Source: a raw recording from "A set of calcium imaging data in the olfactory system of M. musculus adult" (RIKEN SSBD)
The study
In vivo two-photon GCaMP imaging of the adult mouse olfactory system (sensory neuron cell bodies, their axon terminals in glomeruli, and mitral/tufted cells), comparing activity during nasal airflow and during odors at several dilutions.

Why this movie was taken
One recording of a series pairing odor with periodic or continuous airflow; this one is captioned periodic, one artificial sniff per 0.6 s (inferred). It shows mitral/tufted cells of the olfactory bulb, probably dendrites in glomeruli (inferred); GCaMP variant not recorded. Odor: amyl acetate 1:1000 (inferred from the file label). Both panels show the same 509 x 24 µm strip, 0.66 µm per pixel. Top: gray fluorescence, fixed contrast, lightly smoothed. Bottom: dF/F against the mean of 41-46 s, 4 µm blur: black no change, red +30%, yellow +80%, white +150% or more, blue -25%, cyan -50%. 188 frames, 0.106 s apart, each the mean of 3 scans, cover 41.0-60.8 s of a 315 s recording. Stimulus times are not recorded; the first of six odor presentations is inferred at about 48 s. No breathing trace; no motion or bleaching correction, and detector offset is not subtracted.

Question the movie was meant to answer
Does fluorescence in this strip change with the odor or with the airflow pulses, and if so where and when?

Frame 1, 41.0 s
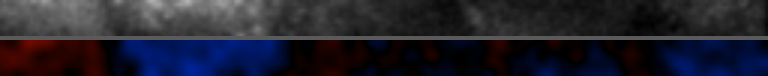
Mitral and tufted cells, the output neurons of the olfactory bulb, probably contribute the GCaMP-filled dendritic tufts seen here. In the mouse bulb, each tuft normally enters one glomerulus, where axons of sensory neurons sharing one odorant receptor release glutamate onto it, while periglomerular and short-axon cells adjust that drive. Calcium enters the tufts with synaptic input and spikes, so GCaMP brightness tracks activity, smoothed by the indicator's slow decay. Airflow without odor can also drive the bulb, in part because some sensory neurons respond to mechanical pressure (PMC7378796). The experiment asks whether artificial sniffs every 0.6 s, and later amyl acetate, change this activity, and in which glomeruli.

About 7 s before the inferred odor, the tissue is already uneven. Two bright, neighbouring territories, roughly 70 and 100 µm wide and split by a dim gap, are probably separate glomeruli, and dimmer stretches farther along may be others. Calcium signal in the one at the strip's end is about 6% above its 41–46 s mean, while its larger neighbour is about 10% below, and most of the dimmer neuropil sits near baseline. Opposite signs across a sharp border would fit two glomeruli meeting one airflow drive at different delays, or two independent activities; a single frame cannot separate these.

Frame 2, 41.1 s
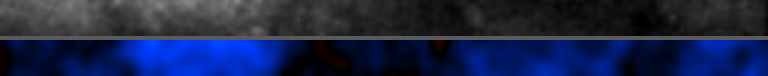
Calcium is falling in both bright glomerular territories at once, as expected if the mitral and tufted tufts are between bursts of input, clearing calcium while GCaMP releases it. In about 0.1 s the end territory drops from modestly above its mean to about 5% below, and its larger neighbour sinks further, to roughly 20% below. The dim neuropil toward the far end also slips to about 10% below baseline, while the stretch just beyond the larger territory stays near it.

This shared fall favours a common drive, with the end territory lagging or simply starting from a higher level. One airflow cycle lasts about six frames, so a falling phase after a sniff would fit, but one step cannot show a rhythm. A loss of about a tenth of the signal in 0.1 s is within reach of a quick GCaMP variant. Sideways movement is negligible here, but a small shift in focus could add to the drop.

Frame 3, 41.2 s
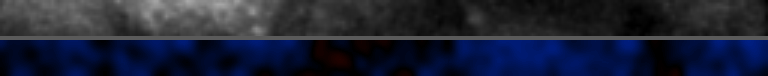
Calcium is recovering mainly in the larger glomerular territory, which suggests that its mitral and tufted tufts have just begun to receive a new burst of glutamate from their sensory axons. In about 0.1 s its GCaMP signal climbs from roughly 20% below the mean to only about 5% below it. The end territory stays about 5% under its mean, and a dim stretch toward the far end stays near 10% below, so the rise starts locally. Each glomerulus has its own receptor input, so it could meet the same airflow with its own strength and delay.

A common drive therefore need not move all territories in step. The territory gains over its whole breadth while fine structure at its edge stays in place, so sideways movement is unlikely to explain the rise; a brief focus shift remains possible. Repetition every 0.6 s would favour airflow drive, although pressure-locked movement could follow the same rhythm.

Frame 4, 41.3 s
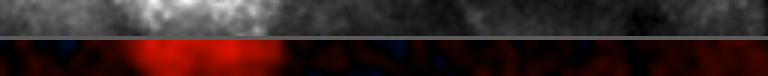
The mitral and tufted tufts of the larger territory now take up calcium together, as expected when their shared sensory axons deliver a strong burst of glutamate. In about 0.1 s their GCaMP signal jumps from about 5% below its mean to roughly 20% above, throughout about 100 µm and with sharp borders. The end territory only returns to about its mean. In other work, mostly in slices, external tufted cells excite mitral cells through glutamate spillover, and gap junctions couple mitral cells (PMC8578712), which may help the tufts of one glomerulus act as a unit and probably contributes to this shared footprint.

The step at 41.2 s was therefore the onset of this burst, and sideways movement is an unlikely cause, since it should leave paired gains and losses at the borders. The dim neuropil toward the far end also rises by about 11 percentage points to just above its mean, which probably reflects weaker shared drive. Odor is not expected for several seconds, so an airflow pulse is the leading candidate; ongoing activity remains possible.

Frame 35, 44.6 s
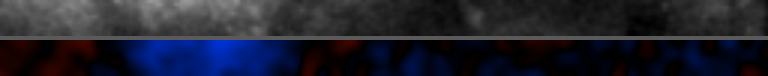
The bulb appears to be in the same state as 3 s earlier: the mitral and tufted tufts of the larger glomerulus charge with calcium and empty it every 0.6 s. Their signal has peaked about 18–25% above its mean in each of six successive bursts since 41.3 s, most recently at 44.3–44.4 s, and is now about 13% below. This regularity, at the period of the artificial sniff, favours pacing by airflow. In odor-free mice, tufted and, less often, mitral cells lock to the sniff rhythm (PMC7378796). The low is probably a pause between bursts rather than inhibition, because the reference mean includes the peaks.

The end territory is slightly low at 44.3 s and highest around 44.5 s, as its neighbour falls, and the dim stretch toward the far end peaks at 44.4–44.5 s. One rhythm with glomerulus-specific delays fits, probably from differing receptor input; in other work the glutamate input to tufts also differs between glomeruli by tens of milliseconds (PMC8059884). The neuropil just beyond the larger glomerulus barely changes, and the delays differ between territories, so a uniform focus shift is unlikely, though pulse-locked movement could contribute.

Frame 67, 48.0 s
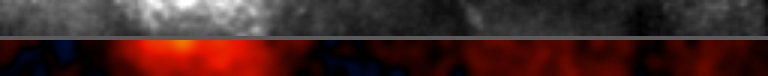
The larger glomerulus still bursts in step with the 0.6 s airflow, and odor has not yet visibly reached the bulb. Its mitral and tufted tufts fall to about 20% below their mean at 47.7 s, begin recovering at 47.8 s, then jump to about 28% above at 47.9–48.0 s, locally near 50%. This repeats the 41.3 s sequence about eleven cycles later, strengthening the case for airflow pacing.

The end territory again lags, still about 7% low at 47.9 s and at its mean at 48.0 s, while far neuropil rises modestly after a shared dip.

The latest peak coincides with the inferred odor time, but the burst at 47.4 s was as strong, at 27%, after a run at about 18–23%. No other territory rises above its usual cycle. The small increase is therefore more likely ordinary variation or slightly stronger airflow than amyl acetate, whose receptor input should recruit glomeruli by their own sensitivities. A rise outside the airflow pattern would be the clearer sign of odor.

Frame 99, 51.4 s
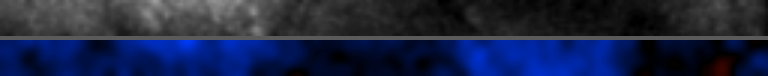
Amyl acetate has probably just driven most glomeruli in this strip through a strong two-burst response, and the tufts have now dropped back to the airflow rhythm with one glomerulus depressed. From 48.9 s the end glomerulus and a sharp-edged dim stretch about 110 µm wide, evidently another glomerulus, take up calcium first. The larger glomerulus follows 0.1 s later, and the far end and a narrow patch beside the larger glomerulus climb more slowly. At 49.0–49.5 s they peak about 140%, 110%, 56%, 85% and 70% above their means. A second burst follows 0.6 s after the first, with the next airflow pulse or a pulse of odor. Between bursts the larger glomerulus falls below its mean while the far end stays high. Such different delays and durations probably reflect each receptor's own input; the intervening neuropil gains only about 15%, which argues against a general focus change.

Most territories are near their means by 50.4 s, the far end a little later. The dim glomerulus then sinks to about 16% below at 51.3 s, with its airflow swing roughly halved, and the larger one's bursts weaken to about 12–19%. This follows strong excitation, so receptor adaptation or transmitter depletion could cause it, as could periglomerular and short-axon inhibition. In other work suppressed mitral and tufted calcium usually came with reduced glutamate input (PMC8059884), favouring the first group.

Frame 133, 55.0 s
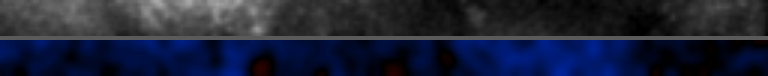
The glomerular tufts still follow the airflow rhythm, and the dim glomerulus depressed after the odor burst has largely recovered. Its signal ran about 10% below its expected airflow cycle at 51.4 s, about 6% below at 52.0–52.4 s and 2–4% below from 53.3 s on, while its airflow swing grew back from about 12 to 20 percentage points. In the last cycle it reaches a few percent above its mean at 54.6 s, with a brighter spot at its near edge, then falls to about 12% below by 54.9 s. Mean and swing recovering together over 2–3 s fit input or excitability returning, though slow focus drift could mimic part of it.

The larger glomerulus has regained bursts of about 20–24% above its mean since 52.1 s, as before the odor; after the latest it falls to about 23% below within 0.3 s, then begins refilling. The odor response has therefore left it no clear lasting gain or loss. The end territory hovers near its mean at 54.7–54.8 s, after its neighbour has started to fall, so its weak rhythm keeps the same delay. Fine structure stays in place, so sideways movement does not make this rhythm.

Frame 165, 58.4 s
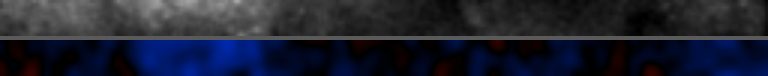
The airflow-paced bursts continue, and the dim glomerulus that was low after the odor response is back in its ordinary cycle. Calcium there rises about 6–9% above its mean at 58.2–58.3 s and is about 2% below at 58.4 s, and its average level has stayed within about 2% of its expected airflow cycle. Its depression has therefore worn off, and nothing in this interval suggests renewed odor drive.

The larger glomerulus's tufts stand about 19–26% above their mean at 58.0–58.2 s, then drop to about 11% below by 58.4 s. Bursts since 56.9 s have peaked at 26–30%, slightly above those just before, but similar to the strongest airflow bursts at 47.4–48.0 s, so they fit ordinary variation or stronger airflow. The end territory peaks weakly, about 3% above its mean at 58.2–58.3 s, slightly after its neighbour. Bright beads at the larger glomerulus's margin keep their places while the signal swings, so sideways movement contributes little; a small focus component is still possible.

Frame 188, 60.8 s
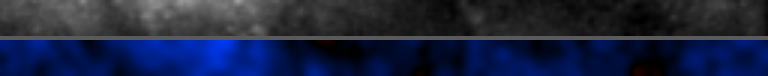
The larger glomerulus completes another airflow-paced burst, with the brief odor response of 48.9–50.4 s long over. Its mitral and tufted tufts stand about 23–24% above their mean at 60.5–60.6 s, four cycles after the similar peak at 58.2 s, then fall to about 15% below by 60.8 s. That loses roughly a third of the signal in 0.2 s, plausible for a fast indicator, and the margin beads stay in place throughout, so sideways movement is small, though a focus shift could add to it.

The once-low dim glomerulus rises to about 11% above its mean at 60.6 s, is still about 6% above at 60.7 s, when its neighbour has largely emptied, and dips at 60.8 s, so its depression has gone. The end territory barely reaches its mean at 60.6 s and falls to about 8% below, a weak version of its usual delayed cycle.

Overall, airflow paces this strip throughout, most strongly in the larger glomerulus, while amyl acetate probably evoked the one brief, much larger response that spread across most glomeruli and then faded.

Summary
Mitral and tufted cells probably dominate the GCaMP signal here. Their dendritic tufts take up calcium when sensory axons in their glomerulus release glutamate, while local interneurons shape that response. The strip holds several glomeruli. The larger bright one filled and emptied every 0.60 s throughout, usually swinging from about 20–25% below its mean to 18–30% above. The end territory, a dim stretch about 110 µm wide and the far end followed the same rhythm at about ±7–11%, delayed by up to 0.07 s.

From 48.9 s a much larger response overrode this rhythm in most glomeruli. The end territory rose to about 140% above its mean, the dim stretch 110%, the far end 85–90%, a narrow patch beside the larger glomerulus 70% and the larger glomerulus 56%. Two bursts, 0.6 s apart, peaked around 49.2 and 49.8 s; the far end instead stayed raised between them. Most territories were near baseline by 50.4 s. The dim stretch then ran about 10% low with a reduced airflow swing until about 52 s, and the larger glomerulus gave weaker bursts until 51.6 s; both recovered. These percentages are approximate because the detector offset was not subtracted.

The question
Yes to both. Fluorescence changes with the airflow period from 41 to 60.8 s, most strongly in the larger glomerulus. In the companion recording with continuous airflow, from what looks like the same field, this rhythm is absent: swings near that frequency were no more than about 1.5%. That makes airflow pulses the likely pacemaker. Sideways movement was tiny and unrelated to the signal, and neuropil beside the larger glomerulus swung only 3%, so movement is unlikely to be the main cause, though a pressure-locked focus shift is not excluded.

The odor response is the large event at 48.9–50.4 s, seen in the end territory, larger glomerulus, narrow patch, dim stretch and far end, but barely in the neuropil between. The companion recording shows it at the same time and in largely the same places. It also shows two bursts there in most territories despite continuous airflow, so sniff pulses alone cannot explain them; the odor may itself have been pulsed. Odor timing is inferred and no blank-air trial was available, so the link to amyl acetate is strong but not confirmed.

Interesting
1. Airflow and odor favoured different glomeruli. The larger one had the strongest airflow swing (about ±23%) but a small odor gain, while the end territory swung about ±8% yet rose 140%. Receptor types may differ in sensitivity to airflow and amyl acetate, or the bright glomerulus may have less GCaMP range left. I am confident of the difference, less of the cause. Image sensory axon terminals while varying airflow pressure and odor dilution separately.

2. The dim glomerulus was strongly excited, then fell low with its airflow swing about halved, recovering over 2–3 s. Receptor adaptation, transmitter depletion or glomerular inhibition could do this. In other work suppressed mitral and tufted calcium usually came with less glutamate input (PMC8059884). Confidence in the sequence is moderate: the companion recording shows a weaker dip, and this is one presentation. Averaging all six presentations and imaging glutamate, with local GABA receptor block, would test the cause.

3. Glomeruli followed airflow with stable delays relative to the larger one: about 0.07 s at the end territory, 0.045 s in the dim stretch and 0.015 s at the far end. Differing receptor input is likely, as inhalation-linked glutamate timing also varies between glomeruli (PMC8059884). Confidence is moderate, because the delays are shorter than one frame and come from averaging. Faster imaging, varied pulse rate and an activity-independent fluorophore would separate neural delay from focus shifts.

